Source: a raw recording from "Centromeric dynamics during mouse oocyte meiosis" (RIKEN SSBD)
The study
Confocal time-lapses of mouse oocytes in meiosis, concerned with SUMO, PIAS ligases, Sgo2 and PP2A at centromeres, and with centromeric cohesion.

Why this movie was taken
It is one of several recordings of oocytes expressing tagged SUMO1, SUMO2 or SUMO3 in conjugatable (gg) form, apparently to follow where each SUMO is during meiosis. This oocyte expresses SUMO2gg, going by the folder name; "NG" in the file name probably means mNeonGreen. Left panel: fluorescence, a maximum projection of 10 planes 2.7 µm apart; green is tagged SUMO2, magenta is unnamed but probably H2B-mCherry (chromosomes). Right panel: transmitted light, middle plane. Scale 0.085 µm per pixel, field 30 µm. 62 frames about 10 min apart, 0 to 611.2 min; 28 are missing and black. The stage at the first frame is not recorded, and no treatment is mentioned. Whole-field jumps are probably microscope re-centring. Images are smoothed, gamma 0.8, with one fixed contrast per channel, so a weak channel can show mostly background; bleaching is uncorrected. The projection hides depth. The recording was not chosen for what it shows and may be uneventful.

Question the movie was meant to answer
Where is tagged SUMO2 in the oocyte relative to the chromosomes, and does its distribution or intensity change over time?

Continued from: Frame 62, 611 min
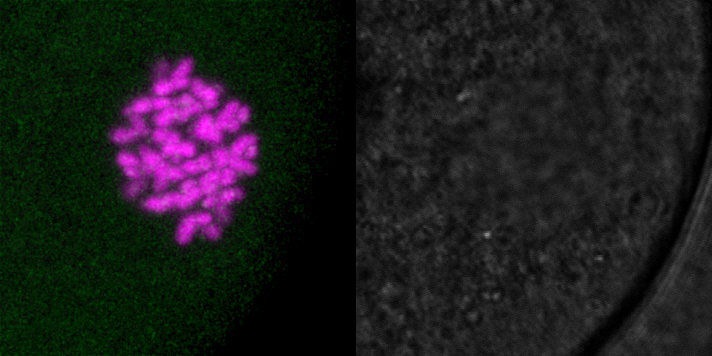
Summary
The oocyte starts in prophase I with chromatin ringing its nucleolus and SUMO2 filling the intact germinal vesicle, enriched on that ring, in a patch near the nuclear edge and in one compact body. By 50 min the envelope and nucleolus are gone, the chromatin has condensed and the diffuse SUMO2 has dispersed; the order of these events is unseen. SUMO2 on chromosomes almost doubles to a peak at 70 min, then falls about six-fold by 180 min, probably through release or deSUMOylation, with bleaching possible. The bivalents spread to about 21 by 22 µm by 120 min, probably pushed by the unlabelled growing spindle, then gather and line up along one axis from about 190 min. Twenty bodies are countable at 291 min, so homologues are still paired. The array tilts from about 381 min, drifts noticeably by 461 min, reads as a side-on metaphase I plate by 511-581 min and is carried along its rod axis to the cortex by 601 min, probably by spindle migration. At 611 min it has tilted again, without evident anaphase I.

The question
The movie answers partly. It clearly shows SUMO2 changing from a strong nuclear pool (0 min) to local chromosome-associated foci after envelope breakdown, brightest at 70 min and weak by 180 min. A few bivalents carry most of it: the central one at 130 min, a rod end at 230 min, and a rod-end patch at 401 min. Several spots sit at bivalent ends or outward tips (571 and 601 min), compatible with pericentromeric chromatin, but most tips have no distinct signal. As foci fade, a very faint, even signal on all bivalents roughly doubles between 150 and 291 min and then levels off. Without a centromere marker, the movie cannot establish centromeric placement. Free and conjugated SUMO2 look alike, bleaching is uncorrected and 2.7 µm plane spacing can miss small spots. It also stops before anaphase I, after which three other SUMO2 oocytes of this set regain SUMO2 across their chromosomes.

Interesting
1. SUMO2 marks bivalents unequally. Particular chromosomes may inherit perinucleolar or chromocentre-associated conjugates. I am fairly sure of the inequality, but not of one chromosome's identity over time. Finer z-sampling with a centromere marker, plus FISH for nucleolar-organiser chromosomes, would test this; a non-conjugatable SUMO2 would test conjugation.

2. The germinal vesicle holds one compact SUMO2-rich body over the nucleolus, no longer recognisable at 50 min. It could be a PML-like or other nuclear body, or an overexpression aggregate. In another SUMO2 oocyte of the set a similar body stays among the chromosomes for tens of minutes after breakdown, so the round focus at 60 min may be its remnant. Its presence is clear, its identity and fate unknown. Endogenous SUMO2 staining with nuclear-body markers and faster imaging through breakdown would distinguish these.

3. The dim cytoplasmic signal climbs roughly ten-fold from 50 to 611 min, in an early step and again during migration, and three other SUMO2 oocytes brighten too. It already rises while chromosomes are far from the cortex, and the chromatin marker does not brighten to match, so depth alone is an unlikely cause. The oocyte may still be making tagged SUMO2, with some released from conjugates; autofluorescence is possible. I am fairly confident of the rise, not its cause. Uninjected controls and translation or SENP inhibition would help.

